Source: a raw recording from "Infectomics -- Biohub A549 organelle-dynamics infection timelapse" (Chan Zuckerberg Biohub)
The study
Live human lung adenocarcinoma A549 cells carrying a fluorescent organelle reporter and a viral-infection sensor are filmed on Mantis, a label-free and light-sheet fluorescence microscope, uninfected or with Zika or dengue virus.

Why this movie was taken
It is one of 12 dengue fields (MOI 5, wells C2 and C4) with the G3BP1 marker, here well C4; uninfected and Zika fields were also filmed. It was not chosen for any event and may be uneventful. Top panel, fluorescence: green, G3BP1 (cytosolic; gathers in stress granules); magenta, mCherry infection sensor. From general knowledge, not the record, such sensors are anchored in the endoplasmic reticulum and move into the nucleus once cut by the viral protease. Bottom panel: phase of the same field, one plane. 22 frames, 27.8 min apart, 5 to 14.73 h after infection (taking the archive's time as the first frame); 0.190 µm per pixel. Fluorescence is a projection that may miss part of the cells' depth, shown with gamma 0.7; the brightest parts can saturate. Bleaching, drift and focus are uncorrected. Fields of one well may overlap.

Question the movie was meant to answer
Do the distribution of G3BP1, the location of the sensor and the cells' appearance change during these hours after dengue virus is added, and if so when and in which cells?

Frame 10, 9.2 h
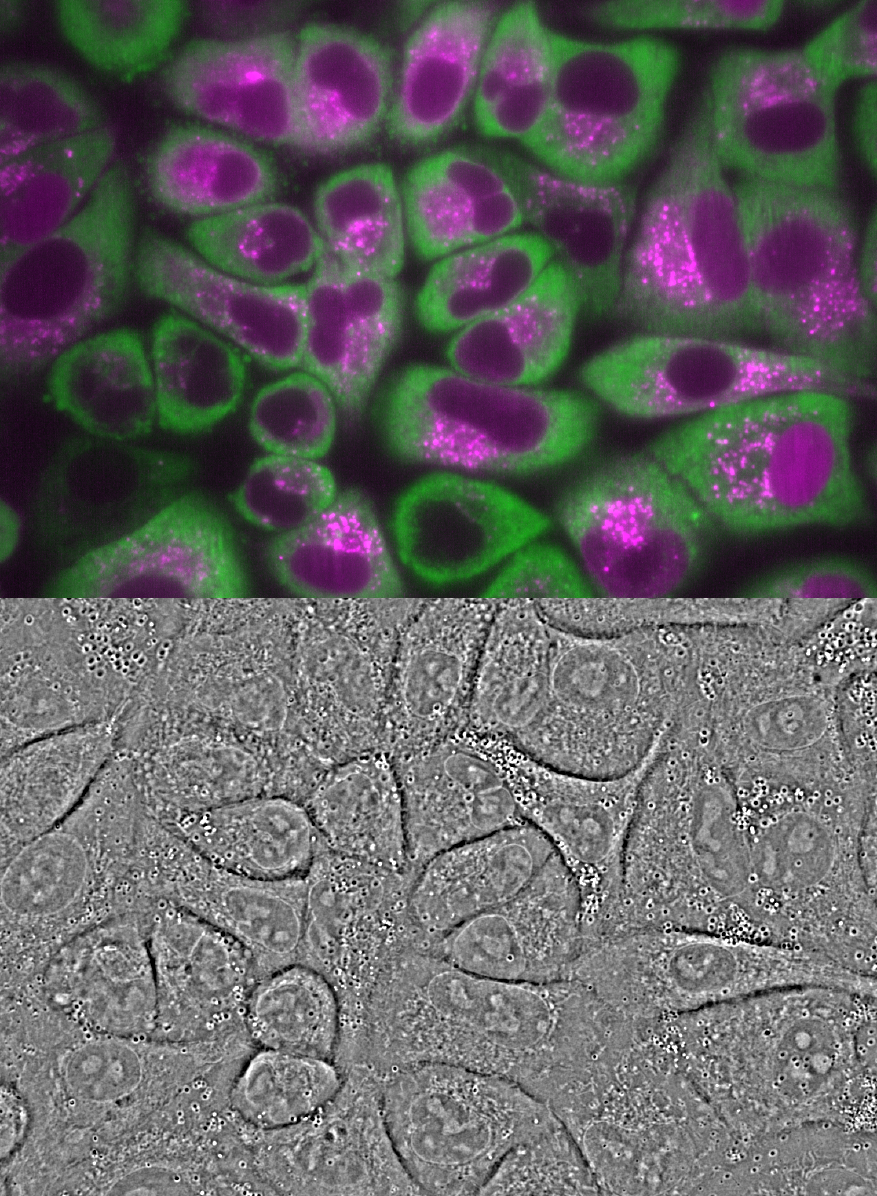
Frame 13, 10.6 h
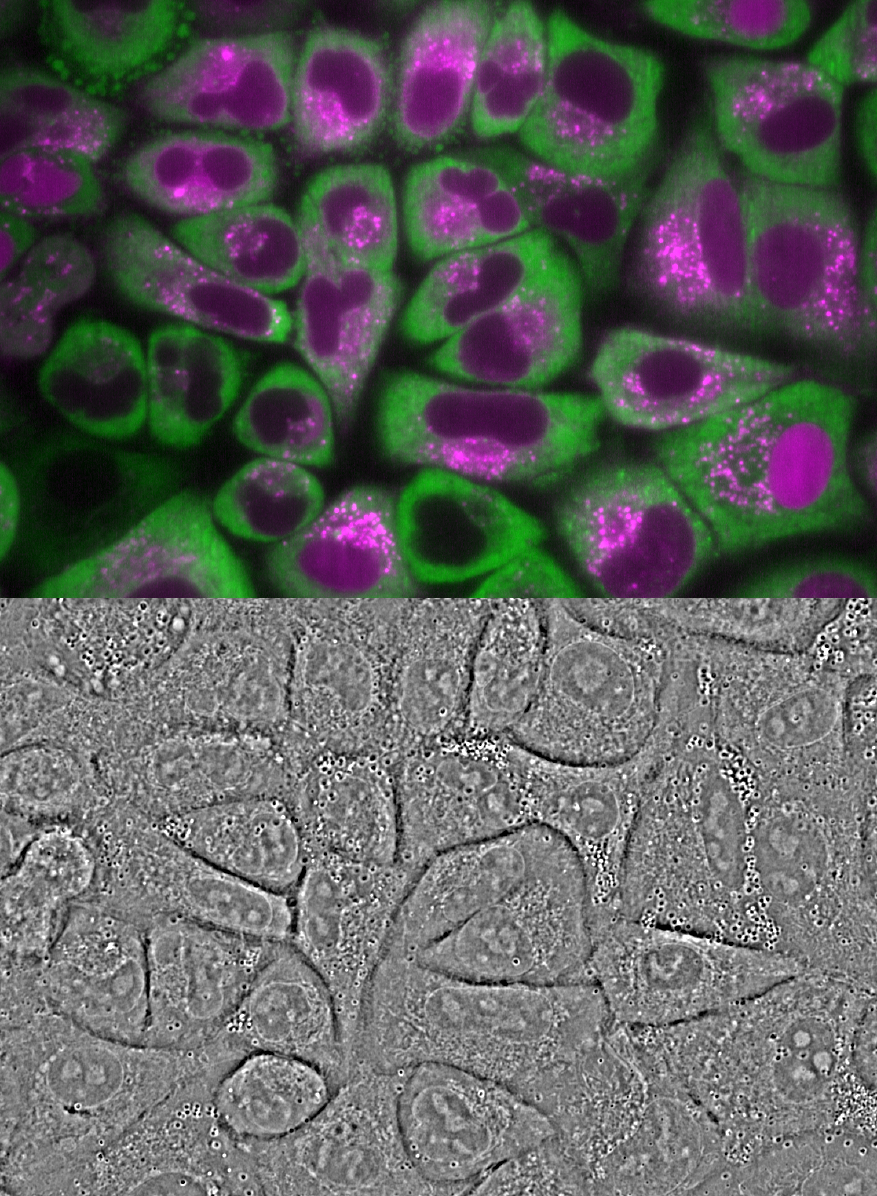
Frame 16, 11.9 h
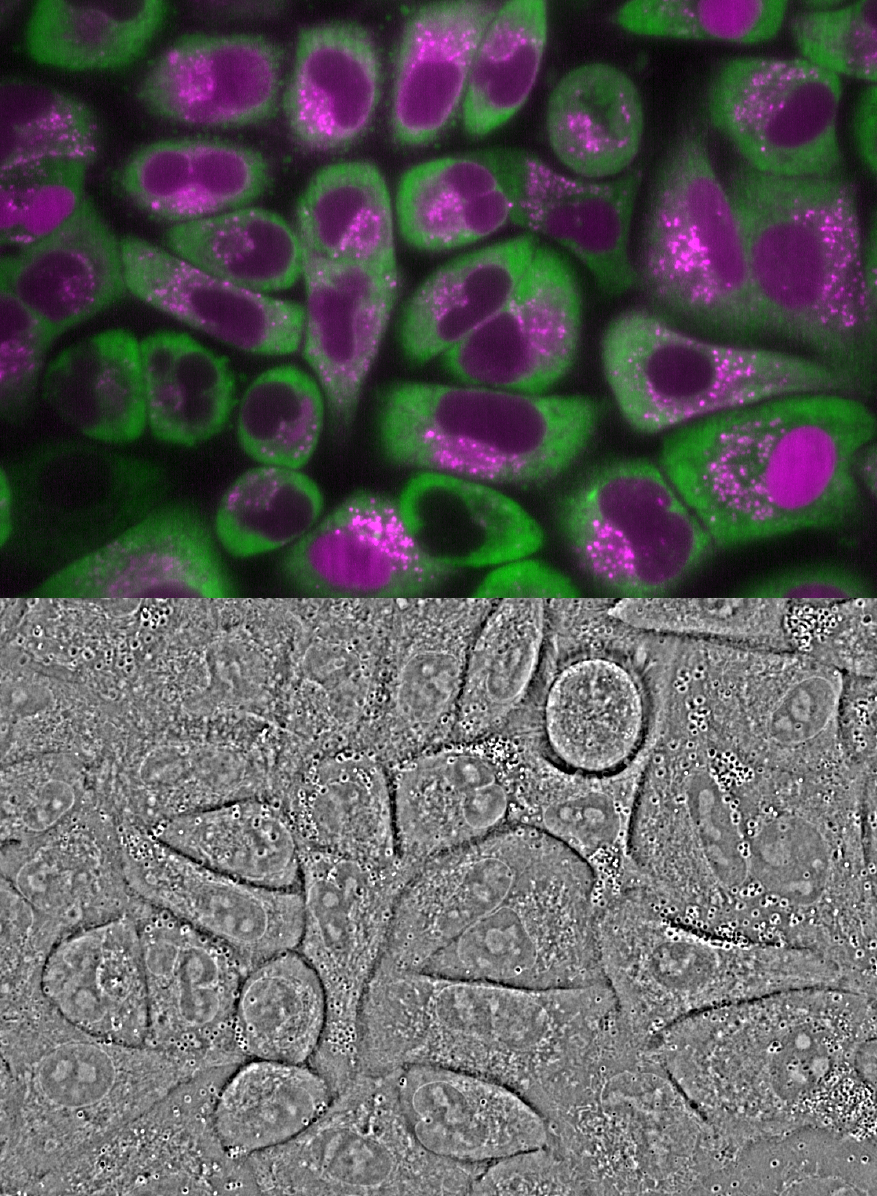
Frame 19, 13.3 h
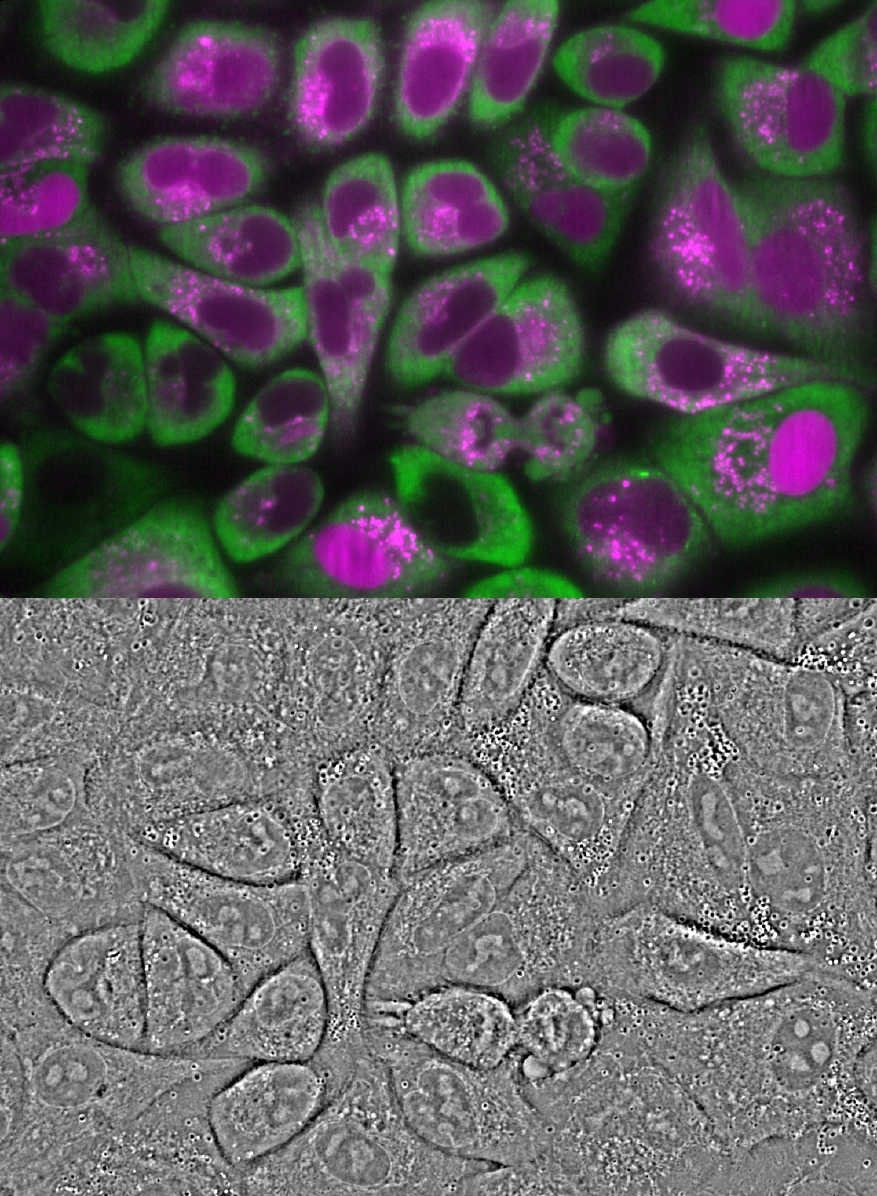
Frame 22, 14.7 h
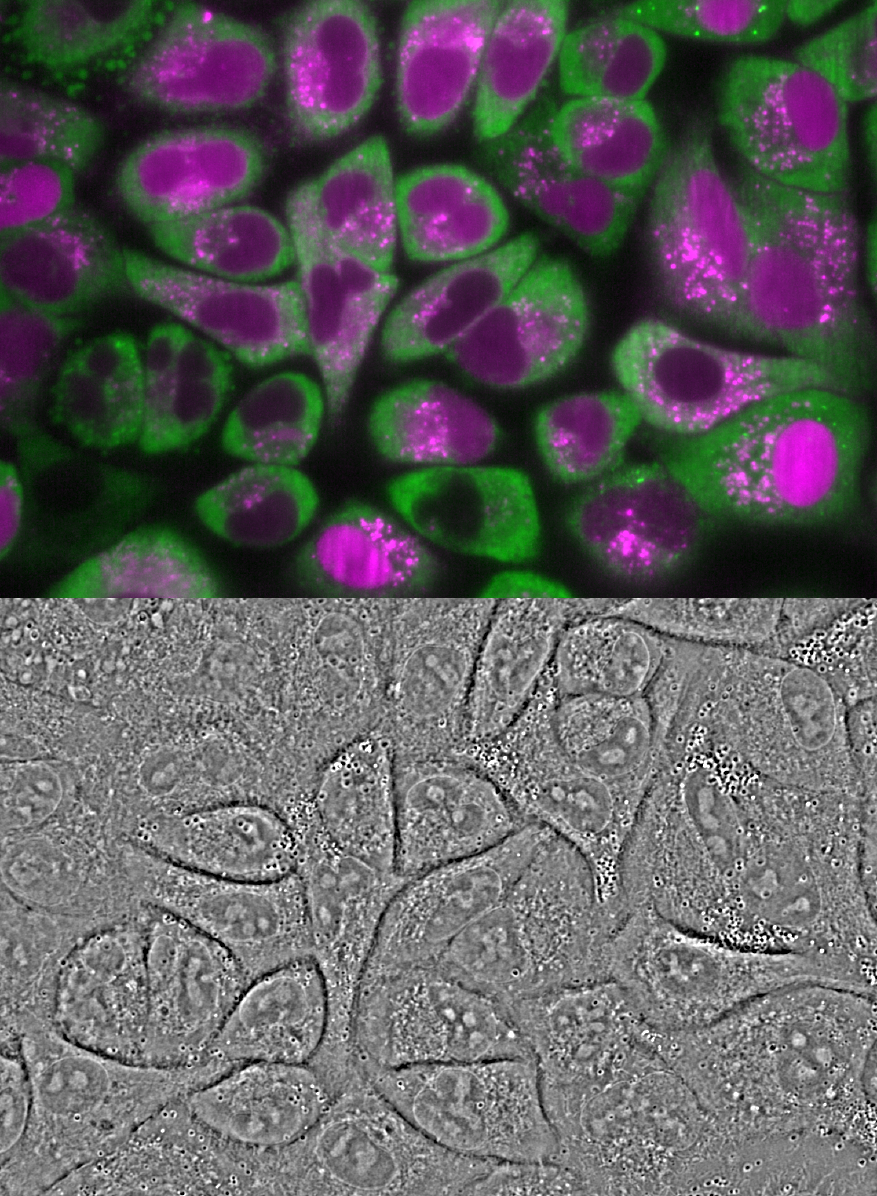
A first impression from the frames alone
G3BP1 foci appear and mostly vanish within two frames in the most sensor-rich cell, while those in the top-edge cell persist. Frames and earlier notes: G3BP1 is smooth at 13.8 h, forms about 30 small cytoplasmic foci at 14.3 h, and about 10 remain at 14.7 h. Nuclear mCherry had already been rising for more than 6 h. The top-edge cell forms fewer, brighter foci at the same frame and keeps them. Established knowledge: G3BP1 foci can be stress granules from blocked initiation, and sporadic oscillating granules are reported in dengue-infected Huh7 cells [PMC5225315]. Inference: translation stalls briefly only after hours of protease activity and then recovers, so earlier pulses could have fallen between frames. The shared onset frame in two distant cells could also mean a common disturbance to which only sensor-rich cells respond.

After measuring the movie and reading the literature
Brief burst of G3BP1 dots in dengue-exposed cells
In a well given dengue virus, the cell with the strongest infection signal in its field suddenly filled with small dots of the stress-granule protein G3BP1 about 14 hours after infection and showed fewer half an hour later, although a focus shift may explain part of that change, and most other strongly signalling cells that were checked made no clear dots.

G3BP1 is normally spread through the cytoplasm and gathers into condensates when translation initiation is blocked or when RNase L degrades messenger RNA. The question was whether a brief burst of them really occurs in the most infected-looking cell of this dengue field.

What cannot be tested comes first: there are no z-stacks, so loss by dissolution cannot be separated fully from loss by focus, and no readout of translation, mRNA or RNase L exists.

The appearance is well supported. The lower-right cell, whose nuclear sensor had climbed fourfold between 6.4 and 13.8 h, kept a smooth cytoplasm through frame 20, held 27 round foci about 0.7-0.8 µm wide in frame 21 and 8 in frame 22, against 0-2 in frames 4-20. The foci do not follow the magenta puncta and are not saturation. One further cell, at the top edge, formed foci in the same frame and kept them.

The vanishing is less certain: 1 of these 2 cells. Green-covered area falls between frames 21 and 22 in 5 of 5 fields, uninfected ones included, and rises in 4 of 5 between frames 20 and 21, so the imaged plane or projection probably moved. Steady magenta contrast in the same cell and persistent top-edge foci argue that part of the loss is real.

Foci occur in 3 of 3 other dengue fields, in a few cells each, and in 0 of 2 uninfected fields from one well. One of these cells lacks the sensor. One edge cell in C4_002001 loses its foci within two frames. Onsets spread over frames 17-21, though detections peak in frame 21 in two C4 fields, so a well-level disturbance is not excluded.

The link to sensor level came out against the first reading. Of 11 bright nuclei viewed in the three C4 fields in frame 21, 2 sit in cells with clear foci. Three C4_001001 clusters lie beside nuclei half as bright, and a neighbour with a dim nucleus carried foci for hours.

Two known behaviours could explain this. Dengue mostly suppresses stress granules, but sporadic oscillating ones were reported in infected Huh7 cells (PMC5225315). In A549, RNase L, often activated by dengue (PMC8177694), gives small punctate G3BP1 bodies (PMC7008361). The movie cannot separate them. I judge this a probably real, modestly interesting case of a known kind. Faster z-stack imaging with per-cell counts, eIF3 and poly(A) staining, and RNase L and PKR knockout cells would decide.

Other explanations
1. Focus or limited projection depth (about 50% that it contributes substantially to the loss, 15% that it explains all of it, about 7% that it explains the appearance). For: area changes in uninfected fields too, frames 20-21 and 21-22; the neighbour's spots also dim in frame 22. Against: top-edge foci stay bright, magenta contrast is stable and earlier larger-area frames lack foci.
2. RNase L-dependent bodies rather than stress granules (about 40% of the true-condensate case). For: small, round, many, in A549; RNase L gives such G3BP1 bodies (PMC7008361) and is often active in dengue-infected A549 (PMC8177694, a check, at 48 h). Against: fast partial loss may not fit; no RNA readout.
3. Common disturbance in well C4, perhaps with selective response (about 15%). For: two cells share the onset frame, and detections peak in frame 21 in both the main movie (70, 112, 97) and C4_001001 (46, 107, 74), which are also sharper frames. Against: other cells start in frames 17-19, and the two uninfected fields do not peak (28 and 15 in frame 21).
4. Reporter overexpression or spontaneous granules unrelated to infection (about 15%). For: foci in a sensor-dim cell and a cell without sensor. Against: not seen in 2 uninfected fields, a small sample.
5. Bleed-through, saturation or splice (under 2%): checks.

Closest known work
Nearest: PMC5225315 (passages read). Dengue represses host translation initiation yet suppresses stress granules in Huh7; it recalls that the same group earlier found 'few sporadically oscillating SGs' in dengue-infected Huh7. Same: rare, transient granules under dengue. Differs: Huh7, no protease sensor in the passages read; its own eIF3B staining found no granules in dengue-infected cells. Left as new: G3BP1 foci beside a protease sensor in live A549 before 15 h, and poor agreement between the two in 11 bright nuclei. The 2012 Cell Host Microbe study behind that remark was not found or opened.
PMC7008361 (passages read): RNase L makes small punctate G3BP1 bodies, live in A549 with PABPC1 and in U-2 OS with GFP-G3BP1, after poly(I:C). Same: small round foci, A549. Differs: dsRNA, no virus in the passages read.
PMC8177694 (read in part): RNase L active in most dengue-infected A549 cells at 48 h, heterogeneous. Differs: fixed, MOI 0.1, no G3BP1 dynamics in the part read.
PMC10653888 and PMC8857493 (openings only): PKR-dependent eIF2alpha phosphorylation peaks at 24 h in dengue and Zika; flaviviruses use VCP-NPL4 to disassemble stress granules.

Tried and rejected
A low-threshold spot detector gave about 1000 hits per frame and did not discriminate; one detector run printed nothing. Raised thresholds separate the visible case (27 against 0-2). The all-frame cluster search still flags cell-edge microspikes and blebs (main movie frame 5: 16 and 13 detections) and uninfected texture (up to 10), so it is not a granule count and positives were judged by eye. Nuclear tracking failed in frame 22 and the edge measure returned nan; the frame-22 centre in a check was set by hand. Bleed-through rejected. Phase shows no matching change in nucleoli or rounding. Plate-wide synchrony not supported; well-wide partial synchrony in frame 21 remains open. No foci-against-sensor statistics over all cells were made; 3 of 4 listed uninfected and 1 of 2 C2 movies stayed partly or wholly unexamined: two uninfected fields and one C2 field were not opened.

